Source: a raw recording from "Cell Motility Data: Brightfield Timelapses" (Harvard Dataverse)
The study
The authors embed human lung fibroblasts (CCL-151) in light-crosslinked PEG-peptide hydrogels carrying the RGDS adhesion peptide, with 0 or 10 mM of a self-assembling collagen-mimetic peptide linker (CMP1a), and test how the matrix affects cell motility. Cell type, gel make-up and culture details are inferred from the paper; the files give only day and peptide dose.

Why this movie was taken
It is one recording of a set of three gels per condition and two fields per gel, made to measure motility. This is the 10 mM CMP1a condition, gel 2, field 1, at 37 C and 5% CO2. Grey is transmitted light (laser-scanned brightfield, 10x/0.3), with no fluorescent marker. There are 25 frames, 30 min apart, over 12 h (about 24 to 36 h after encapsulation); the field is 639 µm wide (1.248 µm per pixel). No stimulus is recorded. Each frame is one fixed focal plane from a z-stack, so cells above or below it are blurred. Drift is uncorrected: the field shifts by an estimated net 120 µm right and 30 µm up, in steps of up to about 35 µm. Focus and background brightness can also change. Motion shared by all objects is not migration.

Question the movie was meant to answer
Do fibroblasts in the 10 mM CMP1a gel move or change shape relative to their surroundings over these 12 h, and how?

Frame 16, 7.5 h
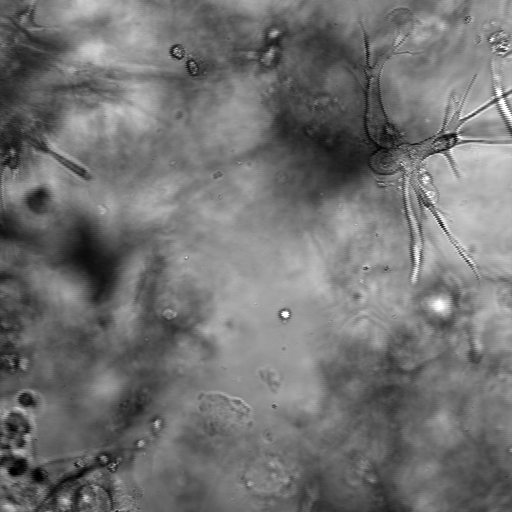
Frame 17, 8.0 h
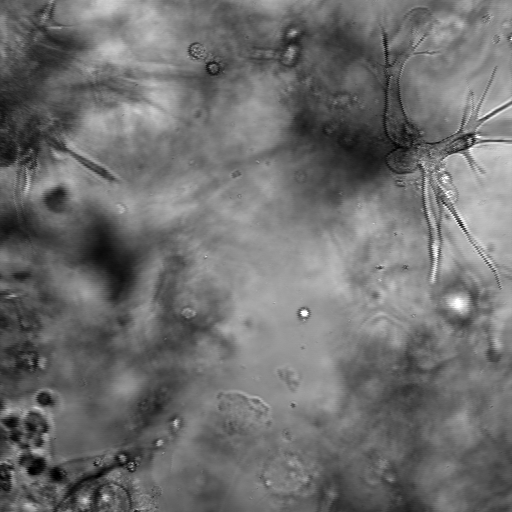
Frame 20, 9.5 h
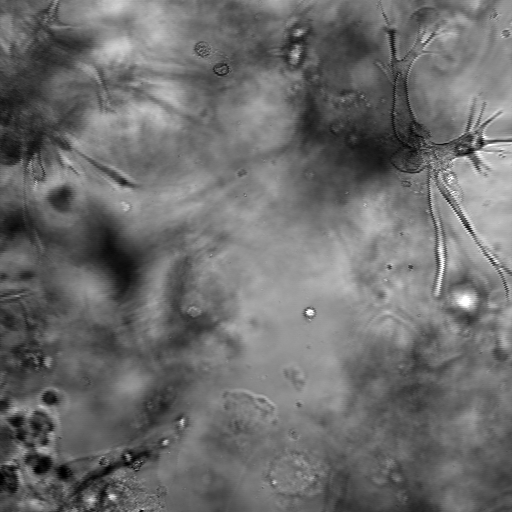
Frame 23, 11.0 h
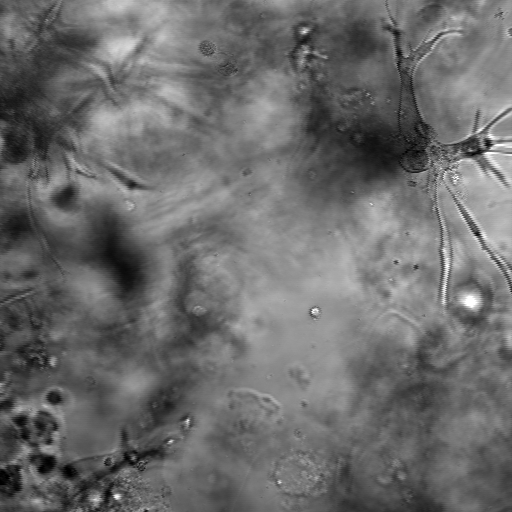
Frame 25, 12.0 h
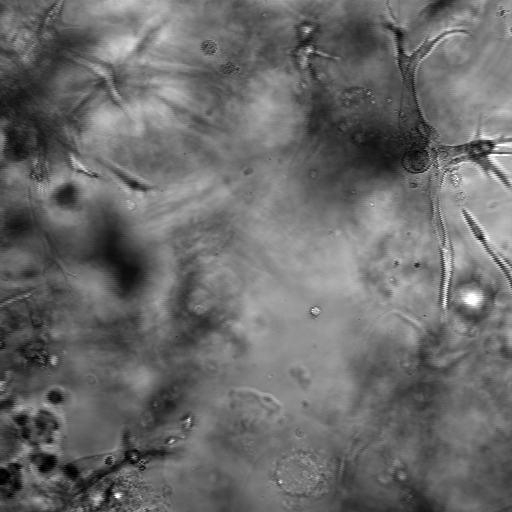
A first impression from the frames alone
The inner lower process thins from its root, as its neighbour did before separating, and may be a second cell preparing to leave. Seen: at 10.0 h the shaft is thick and high-contrast up to the core. By 11.0-12.0 h the stretch next to the core is a faint, thin, beaded line, while the outer part keeps a thicker segment and its tip holds its position. The notes report this root narrowing only for the outer extension, which then lets go at 11.5-12.0 h. Inference: both lower 'processes' may be elongated fibroblasts still tethered to a cluster, with cytoplasm moving outward before rear release. Two such departures about an hour apart would suggest a cluster-wide trigger, such as shared loss of adhesion or a rise in contractility, or softening of the gel around the group. Tilting of the root out of focus is the main alternative, because focus changes late in the movie.

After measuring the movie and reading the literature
Thinning cell arm with a new strand beside it
One arm growing out of a clump of fibroblasts becomes narrower near its base over about four hours but never lets go, and part of what looked like its thinned base is a separate new strand beside it; similar thinning occurs in a gel without the collagen-like peptide.

Three tests this claim needs could not be run: width in neighbouring z-planes, a nuclear or membrane label, and frames after 12 h. What follows is one shaft in one plane, with three comparison shafts.

The inner lower arm does narrow between its root and mid-shaft. After correcting scan-line offset and drift, wall separation at y=225 falls from 12.3 um at 7.5 h to 9.1 at 10.0 h and 7.1 at 12.0 h; neighbouring rows agree in direction. Most of this precedes the claimed window. Between 10.0 and 11.5 h the mid-shaft is flat, and part of the fall occurs only in the last frame. The width of the bright core beside the root shows no trend through 10.5 h. The distal part widens at y=260 but not clearly at y=270.

The tip does not hold still: it advances 37 um from 7.5 to 12 h, slowing late. And part of the faint beaded line is another structure, a strand left of the shaft whose free end is further from the core in each frame from 11 to 12 h. Its texture trace is supportive but not clean.

Single-plane selection could produce some of this. Static dots sharpen, a body beside the root blurs, and distal contrast falls too, so local focus changes. A sharpening core cell and converging walls speak against defocus as the whole cause, but do not exclude it.

Root thinning also appears in 2 of 5 other movies. In a gel without peptide, an arm's root thins and it comes free as a spindle between frames 20 and 22, so that arm was a separate cell and the peptide is not required. In another 10 mM gel a similar shaft thins to a thread yet stays attached for about 4 h, while its root darkens from the core side. In all, 2 of 4 thinned shafts detached, so thinning does not predict departure here.

The likeliest reading is ordinary mesenchymal migration, with front extension and rear release, as already filmed for human fibroblasts in degradable PEG gels (PMC3857815). That the inner shaft is a whole cell, that its material moved outward and that it would have left are untested. A cluster-wide trigger is not supported: one shaft departed here, not two, and adhesion, contractility and softening were not measured.

What remains unexplained is the strand. A second cell following the first is possible, but only 1 of 4 shafts shows such a strand, a second is tentative, and neither shaft that detached showed one. The source paper could not be read.

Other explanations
1. Focal tilt or z-drift as main cause, about 20%. For: static dots sharpen (1.7 to 4.0), the granular body beside the root blurs (7.4 to 5.4), distal contrast also falls, and the largest mid-shaft drop is in the last frame. Against: the core cell sharpens (8.3 to 11.2), walls approach one another from 8 h, and y=260 widens. Not excluded without z-planes.
2. Remodelling of a long protrusion of a cell whose body stays in the core, about 20%. For: the thick segment begins at the old branch point and its shoulder stays at y=240-249; the root stays joined; no nucleus seen. Against: 1 similar shaft, in the 0 mM gel, ended as a free cell.
3. Cluster-wide trigger, under 5%. Only 1 of 2 shafts departed, not two; thinning began hours earlier; other processes remain attached. Adhesion, contractility and gel softening were not measured.
4. For the strand alone: a split fibre, retraction fibre or tunnel wall of the same shaft, or a pre-existing process coming into focus, together at least as likely as a follower cell. For: it merges with the shoulder at 12 h, and focus changes locally. Against: its free end is further from the core in each of three frames.

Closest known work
Nearest, PMC3857815 (opened): human dermal fibroblasts in MMP-degradable RGD PEG gels migrate by elongation, attachment, cell body translocation and rear release, in time-lapse. Same: fibroblasts, PEG-peptide gel, stage order. Left as new: only lung fibroblasts in a cluster, and the unexplained strand beside a thinning shaft.
PMC6863396 (opened): mechanism of rear retraction in 3D matrix; fast cells have rounded rears, while fibroblasts were mostly slow, elongated and poorly polarised. Mainly cancer cells, fibrillar matrix.
PMC6342997 (opened): cancer cells migrate along elongated fibroblast protrusions in collagen; resembles growth along a shaft, differs in cell type and matrix.
PMC10980809 (abstract only): cells make routes or use existing microtracks. PMC7984637 (abstract only): rear-retraction modelling.

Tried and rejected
Could the data handling produce it? Each movie is one plane picked from a z-stack, so tilt or drift in z could produce fading and some of the apparent narrowing, and could bring the strand into view. Odd/even scan offset makes edges look beaded; corrected here. No time averaging is recorded; my profiles average 5-9 rows, and at 11.5-12 h they mix shaft and strand, so failed values were discarded. Focus controls were mixed. Strand texture was non-monotonic at several heights (y=191: 7.6, 7.2, 5.4 in frames 23-25). In gel 1, registration failed at frame 13 (score 0.08), the width tracker was unreliable at the root, and the widest part also narrowed later (y=410: 13.7 to 6.2 um, frames 17-25), as its tip moved on. A peptide-specific effect is not supported: a 0 mM shaft also detached; rates per condition were not compared.

